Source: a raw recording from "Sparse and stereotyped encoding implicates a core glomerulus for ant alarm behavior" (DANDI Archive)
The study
The authors image odour-evoked calcium responses in living clonal raider ants (Ooceraea biroi), giving alarm pheromones, general odorants or paraffin oil (control), to ask how alarm pheromones are represented across antennal lobe glomeruli and how alike this is between individuals.

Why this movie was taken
It is one recording of many across odours and ants. Here a worker, 97-104 days into adulthood, received 48% 6-methyl-5-hepten-2-one, an alarm pheromone, from 2.3 to 7.3 s. GCaMP6s in olfactory sensory neuron axons brightens as calcium rises. Right antennal lobe, two-photon; up is lateral, right anterior, though the picture may be rotated or mirrored. Left panel: fluorescence, dim planes brightened. Right panel: rise over pre-stimulus baseline, black (0% or less) to white (+150%); falls are not shown, and movement or depth drift can cause speckle, patches or bright edges. Both are maximum projections of 8 planes, 15 µm apart (35-140 µm deep), so depth is lost. Sideways movement was cancelled plane by plane; depth drift and bleaching were not corrected. One volume in 3 is kept: 40 frames, about 3.6 s apart, 0 to 141.5 s, so few frames fall within the odour period. Pixel 0.385 µm.

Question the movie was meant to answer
Does calcium signal in the antennal lobe change around the odour presentation, where, and for how long?

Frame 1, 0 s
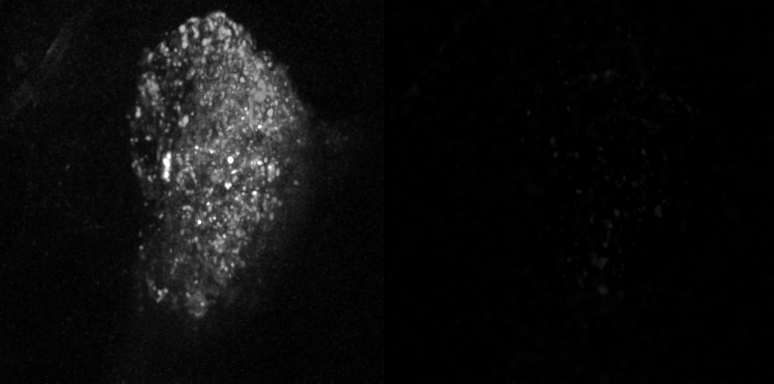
The antennal lobe is at rest, before any odour arrives. It is the ant's first olfactory relay. Sensory neurons in the antenna send axons here, and in insects generally those sharing an odorant receptor converge on the same glomerulus, where they synapse onto projection neurons and local interneurons. Clonal raider ants have roughly 500 glomeruli, of which only a small fraction respond to the alarm pheromones tested in other work [PMC11265976], so an odour could be read from which few become active. When a ligand opens the receptor-Orco channel, the neuron depolarises, spikes travel to its terminals and calcium enters to drive transmitter release. GCaMP6s reports that entry, so it shows the lobe's sensory input rather than its output.

The experiment asks which glomeruli 6-methyl-5-hepten-2-one recruits, and whether their calcium falls again once the odour stops. The axon terminals already fill the lobe with uneven resting fluorescence, which reflects sensor level, resting calcium and axon packing, so bright spots need not be active ones. Some of the brightest compact spots may be autofluorescent or very densely labelled material. The change map is nearly black because this moment is part of its own baseline; it sets the reference and says nothing yet about how quiet the axons are.

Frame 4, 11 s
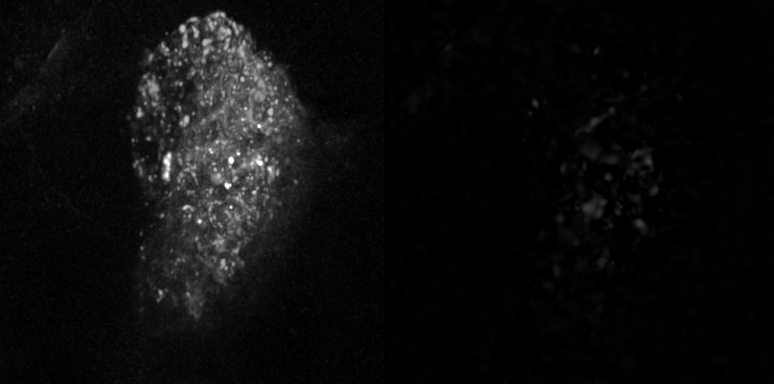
The sensory axons show no clear response during the nominal odour period, but a change begins in the central lobe at 11 s. At 4 and 7 s only weak, scattered rises appear, and the patches at 4 s do not persist at 7 s. By 11 s several central patches are faintly raised, including a roughly round one on the side away from the sparse bright rim, up about 13% after being flat at 7 s. This is not too late for odour drive: in related work from this lab the odour stream itself had a 3 s delay [PMC11265976], and in another trial of this same ant, with 4-methyl-3-hexanol, the axons began to respond only at about 7 s.

Depth movement is a real alternative. Between 7 and 11 s the resting axon texture changes sharply, and a compact bright body in the central lobe that had faded by 4 s returns. Tissue that shifts as the odour arrives could mimic or distort a response, and would also explain the thin streak among the patches. The peripheral glomeruli stay nearly unchanged, so there is no lobe-wide activation, and any response is confined to a few glomeruli.

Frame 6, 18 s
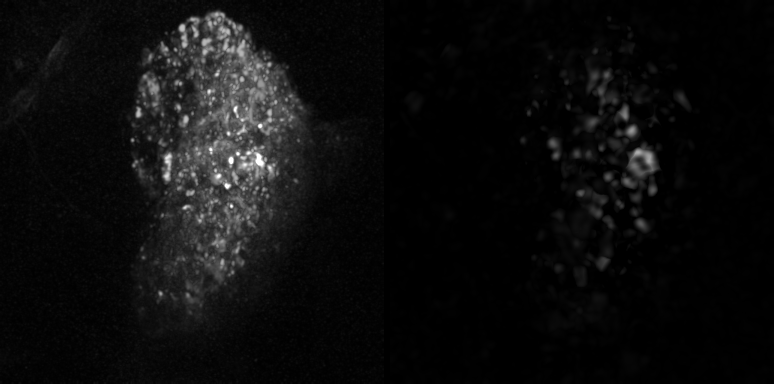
The sensory axons in one glomerulus-sized patch of the central lobe, on the side away from the sparse bright rim, now show a rise that persists and grows: about 13% at 11 s, 27% at 15 s and 55% at 18 s, as a ring about 8 µm across with a darker core. Unlike the earlier flicker, it stays in place, and a ring could reflect terminals packed around a glomerular rim, as in honeybees. It is probably a real, slowly building response to 6-methyl-5-hepten-2-one in one glomerulus. In a second trial of this ant with the same pheromone, a similar patch rises within about 2 µm of this site from about 8 to 10 s and keeps growing to about 25 s.

The timing fits delayed odour drive. In this ant's 4-methyl-3-hexanol trial a different glomerulus rises from about 7 s, peaks at about 10 to 13 s and halves only by about 24 s, so signal outlasting the nominal odour period is normal here.

Movement still contributes. By 18 s many small, separate rises dot the lobe, new compact bright bodies appear at rest-level fluorescence, some inside the ring, and axon texture toward the opposite end of the lobe fades. Most of the scattered rises probably come from tissue shifting in depth, which may also exaggerate the ring.

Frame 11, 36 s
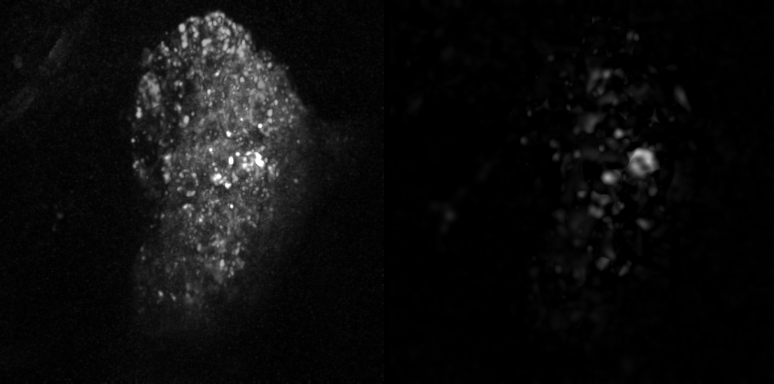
The sensory axons in the ring-shaped patch reach their strongest signal and hold near it. The rise grows from about 55% at 18 s to 76% at 33 s, its dark core partly filling, and is still about 67% at 36 s. Through 22 to 36 s the resting texture around the ring changes little, so a fresh shift in depth is less likely to be driving this growth. GCaMP6s lag alone cannot explain so long a rise; real calcium entry would need continued firing, perhaps from lingering odorant or a slow after-response. In Drosophila, too, some receptor-neuron axons keep raised calcium after an odour ends [PMC5960692].

Much of the surrounding pattern keeps its shape and place, though a few spots fade and a compact one beside the ring brightens at 36 s. A weak patch also becomes clear outside the lobe from about 25 s, where no glomerulus responds, and an elongated, very bright body in the sparse rim has lost about half its signal since 7 s. These suggest that the tissue now sits at a different depth and still drifts slightly, so the ring's size in percent is uncertain. The peripheral glomeruli still show no coordinated rise.

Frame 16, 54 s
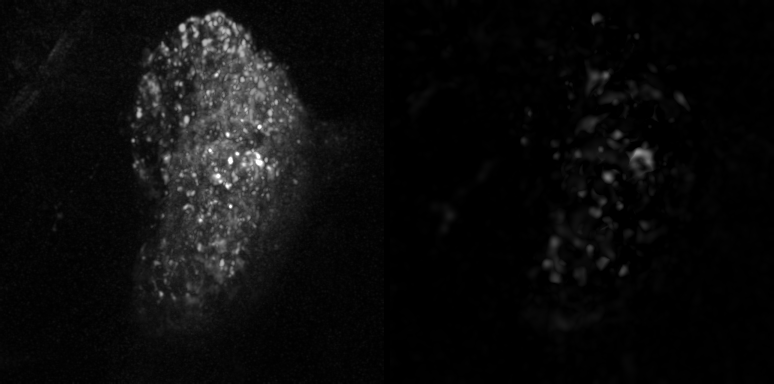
The sensory axons in the ring-shaped patch now lose signal. The rise falls from about 67% at 36 s to 51% at 44 s and 40% at 54 s, and the dark core reopens, with one side of the rim staying brightest. Falling terminal calcium would do this as firing wanes, and the surrounding resting texture stays steady while the ring dims, so a decaying response to 6-methyl-5-hepten-2-one is now the better reading. It is a slow one, far slower than GCaMP6s itself, and slow depth drift could still contribute.

The axons at the end of the lobe farthest from the sparse bright rim do the opposite. One patch there rises between 40 and 44 s to a peak of about 22% at 47 to 51 s, and a second beside it appears at 51 s. A direct response to the pheromone should not start this late. The same terminals brighten at rest-level fluorescence while most of their neighbours keep their shape and place, so these are probably local spontaneous bursts in one or two glomeruli, though a small local movement is possible.

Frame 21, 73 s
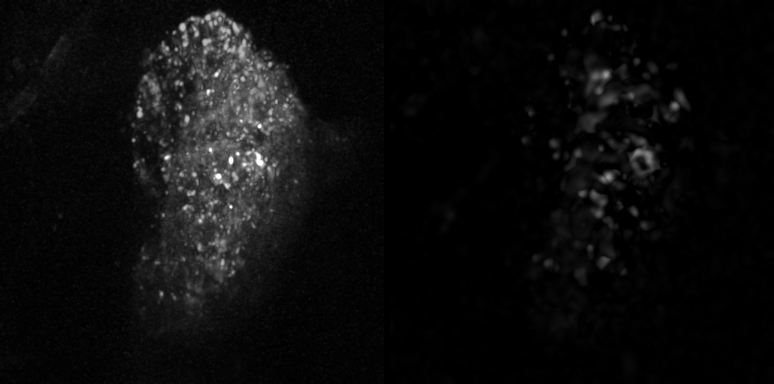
The sensory axons in the ring-shaped patch pause in their decline. The rise dips to about 31% at 62 s, then returns to about 45% at 65 to 69 s and 41% at 73 s with a clear dark core, little more than half its peak. A response waning smoothly would not rebound, so renewed firing or small depth shifts must be added; the frames do not separate them.

The axons at the end farthest from the sparse bright rim lose their late rises. The first patch fades smoothly from about 22% at 51 s to 6% at 73 s, and its neighbour is gone by 62 s. Because each returns toward baseline in place, both now look more like spontaneous calcium transients than tissue that slid into view.

On the opposite side of the ring, irregular patches strengthen and spread by 73 s. A compact spot near the lobe margin there jumps to about 24% in one step while the texture around it holds still, which could be another local burst. The broader patches may instead mark slow drift, and the weak patch outside the lobe also fades, which fits that. No large group of glomeruli rises and recovers together.

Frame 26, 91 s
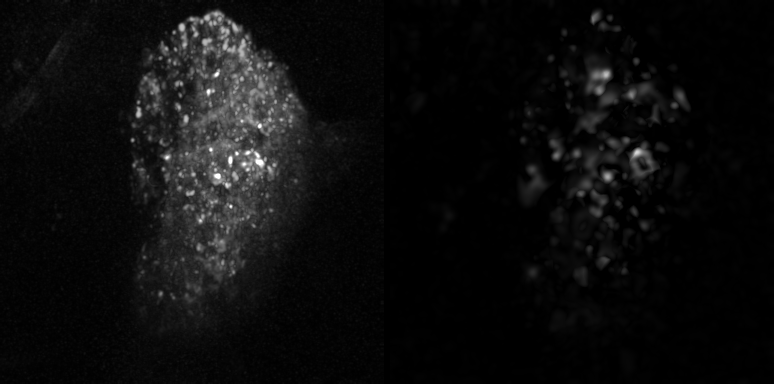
The sensory axons at one edge of the lobe, near the end of the sparse bright rim, produce one of the movie's most calcium-like events so far. A glomerulus-sized patch with a small neighbouring spot is absent at 76 s, jumps to about 35% by 80 s, peaks near 42% at 83 s, then fades to 28% at 87 s and 21% at 91 s. Branching terminals there brighten in the fluorescence too. An abrupt rise and slower fall fit a burst of firing followed by calcium clearance and GCaMP6s decay. Surrounding texture barely changes, so a depth shift is less likely, though a brief local movement is possible.

Starting about 70 s after the pheromone ended, this is probably spontaneous activity in one or a few glomeruli, not a response to 6-methyl-5-hepten-2-one; the same site stays flat in two other trials of this ant. The compact spot near the opposite margin, which jumped at 73 s, peaks at 76 s and has halved by 91 s, in a similar way. The ring is still raised but uneven, about 50% at 76 s, 29% at 87 s and 39% at 91 s, well below its peak, as a slowly waning response disturbed by small movements would be.

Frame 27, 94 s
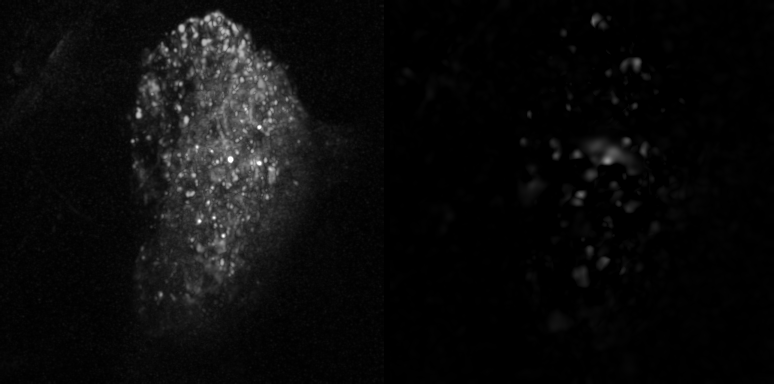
The antennal lobe appears to have shifted abruptly in depth, so most of this change probably isn't the sensory axons altering their firing. Within one 3.6 s step, the ring-shaped patch drops from about 39% to 8%, along with many rises across the lobe. The resting structure changes too: the cluster of bright compact bodies in the central lobe disappears and a different single bright body stands out, while the lobe's outline stays put. Calcium clearance could dim terminals this quickly, but it would not rearrange such bodies. The texture around the ring looks more like its pre-stimulus state again, which suggests the tissue has moved part of the way back.

This weakens the ring's late plateau as calcium, because little rise is left when the tissue is nearer its starting depth; either the active terminals have left the sampled planes, or part of the late signal came from displacement. It does not undo the earlier slow build-up and decline, which happened while the surrounding texture was steady. A diffuse central rise also appears, probably from the same movement, though local firing is possible. The patch that flared at 80 s fades further, as a decaying transient would, but movement now confounds that decline.

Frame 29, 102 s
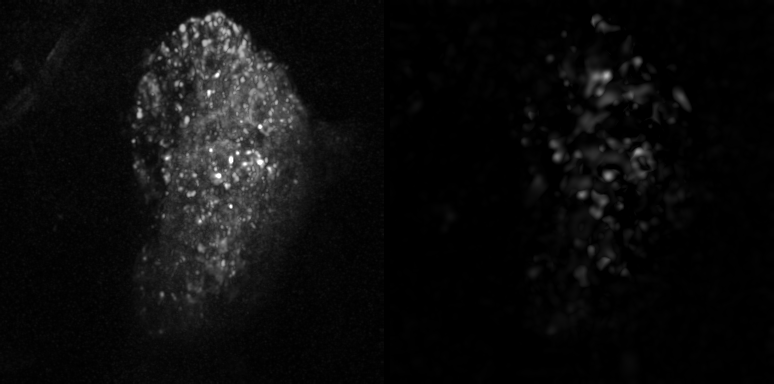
The antennal lobe is probably sliding back toward its displaced depth, so the returning rises need not mean that its sensory axons are firing again. The ring-shaped patch reappears at about 14% at 98 s and 27% at 102 s, where the earlier ring had been. Over the same steps the cluster of compact bright bodies returns to the central lobe, as a strand outside the lobe changes its appearance. Renewed calcium entry could brighten terminals, but it would not rearrange tissue where there are no glomeruli. The ring's abrupt loss and return were therefore mostly movement. It comes back weaker than before the jump and far below its peak, as expected if a slow response is still waning beneath the movement, though an incomplete return in depth would look the same.

The diffuse central rise seen at 94 s is mostly gone by 98 s, so it was probably part of the brief movement, though a short local burst remains possible. New patches spread across the lobe on both sides of the ring and strengthen together with it. Starting about 90 s after 6-methyl-5-hepten-2-one ended, they are unlikely to be an odour response, and a few spontaneously active glomeruli could be hidden among them.

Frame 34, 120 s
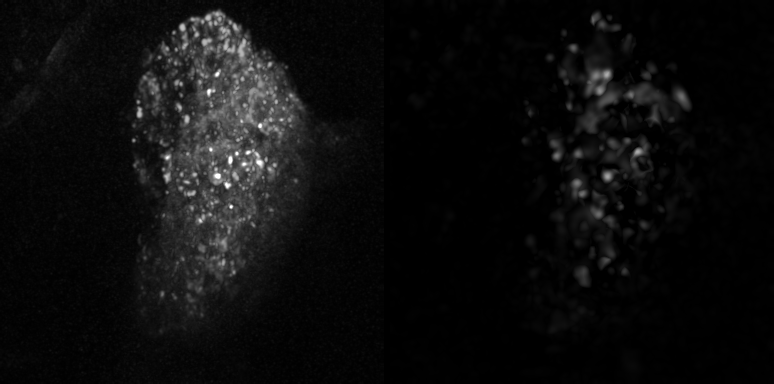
The sensory axons in a small patch between the central lobe and the sparse bright rim show another transient-like rise. The patch is weak at 105 s (about 13%), bright with a small neighbouring spot at 109 s (39%), strongest at 112 s (43%), then falls to about 30% at 116 and 120 s. Its terminals also brighten in the fluorescence, while the texture around them stays almost unchanged as they rise. A fast rise and slower fall could reflect a spontaneous burst in one or a few glomeruli, and starting about 100 s after the pheromone ended it is very unlikely to be an odour response. A fainter spot at the lobe edge toward the far end also appears at 112 s and fades by 120 s.

Depth change is still possible, because the ring dims as the patch peaks, from about 31% at 109 s to 16% at 112 s, and returns only to 22% at 120 s. The broad rises on one side of the ring strengthen over that last step, while a new compact bright body appears in the central lobe, so some tissue is probably still moving in small steps. The ring itself is now at less than a third of its peak, continuing its slow overall fall.

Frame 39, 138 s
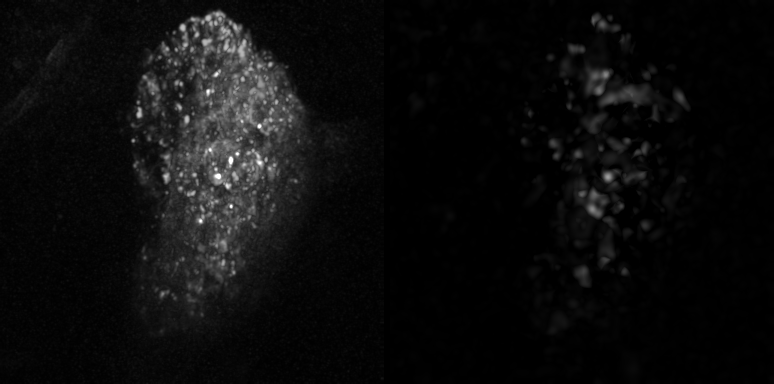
The sensory axons in one oval, glomerulus-sized patch of the central lobe, toward the end farthest from the sparse bright rim, show another transient-like rise. Small spots there enlarge slightly by 127 s (about 19%), merge into an oval with a darker core at 131 s (44%), then dim to about 29% at 138 s without returning to baseline. The texture around the oval barely changes at the jump, so a spontaneous burst followed by calcium clearance is a good fit. Starting more than 120 s after the pheromone ended, it is very unlikely to be driven by odour.

The ring's rim flares on one side at 127 s and breaks up by 134 to 138 s, as several compact bodies beside it dim at rest-level fluorescence; small depth shifts probably shape that detail. Its mean rise is now only about 10%, against 76% at its peak. Much of the surrounding tissue is still in its displaced state, so displacement alone does not keep the ring bright. The ring has therefore risen after 6-methyl-5-hepten-2-one and nearly recovered over about two minutes, which supports a slow calcium response in one glomerulus, though one blurred by movement.

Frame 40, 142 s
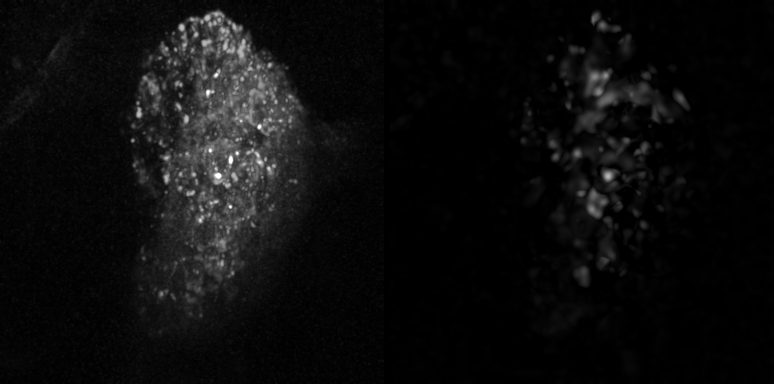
The sensory axons end the recording with many small rises still present, and this last change is probably another small depth shift rather than coordinated firing. Diffuse rises broaden across the central lobe toward the sparse bright rim while several smaller patches keep their outlines. At rest-level fluorescence, some compact bodies brighten as others dim. The strongest central rise sits on a compact bright body inside a dark halo, as expected if that body moved or came into focus.

The oval patch holds much of its brightness, about 32%, and its darker core instead of continuing to fade, which somewhat weakens its case as a calcium transient.

The ring stays low, at about 12%, so the one patch that grew after 6-methyl-5-hepten-2-one has nearly returned to baseline about 134 s after the odour ended. Its return, while other rises stay, sets it apart from the drifting background. This recording therefore probably contains one slow, restricted response in the central lobe, but movement and sparse sampling make its size and exact duration uncertain and could hide others.

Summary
Olfactory sensory axons carry odour input from the antenna into antennal lobe glomeruli, and GCaMP6s reports the calcium that enters their terminals when they fire. During the nominal 6-methyl-5-hepten-2-one period (frames at 4 and 7 s), the axons showed only weak, scattered rises. A ring-shaped, glomerulus-sized patch in the central lobe then emerged at 11 s, reached about 76% over baseline at 33 s, fell to about 40% by 54 s, fluctuated, and was down to 10-12% by 138-142 s. An abrupt depth shift at 94 s removed it for one or two frames. Its onset also coincided with a depth shift, so its exact size is uncertain, but its slow course probably reflects a real odour-evoked response. Smaller, later patches rose and fell locally from about 44, 73, 80, 109 and 131 s; these were probably spontaneous, though the last had not recovered by the end. Many other rises persisted across the lobe and mostly reflect displaced tissue.

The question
Probably yes, in one place. The signal changes in a single glomerulus-sized patch of the central lobe from 11 s, peaks at about 33 s and takes roughly two minutes to fade. Three findings favour calcium. In a second trial of this ant with the same pheromone, a similar patch rises at the same place from about 8 to 10 s. In the 4-methyl-3-hexanol trial of this ant a different glomerulus responds most strongly, also from about 7 s, so this onset fits the delivery delay. And the ring fades while much of the surrounding tissue stays displaced and other rises persist. Against it, the lobe shifted in depth between 7 and 11 s, and at 94 s, when the texture moved back toward its starting state, little rise remained; part of the late plateau may be displacement. No paraffin oil trial was available for comparison. There is no lobe-wide activation. Weak or brief responses elsewhere could be hidden by movement and 3.6 s sampling.

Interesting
1. The ring's calcium seems to outlast the odour by far more than GCaMP6s decay. Lingering odorant, slow receptor shut-off or continued firing could do this; confidence that it is a real response is moderate. Imaging a single plane through this glomerulus with a calcium-insensitive marker, and measuring odorant at the antenna, would test it.

2. Local patches rise abruptly and fade more slowly long after the odour, most clearly at the lobe edge from 80 s. They may be spontaneous bursts in one or a few glomeruli; confidence is low to moderate. Clonal raider ant pupae have spontaneous calcium transients in these neurons [PMC13733831]. Faster imaging of adults without odour, before and after silencing the antenna, would test this.

3. The tissue shifted near odour arrival and again, partly reversibly, around 94-102 s. Muscle contraction, gut movement or a struggle could cause this, and the first shift might be odour-triggered behaviour. Movement is likely, its cause unknown. Filming the antennae and body during pheromone and paraffin oil trials would show whether such shifts follow odour.

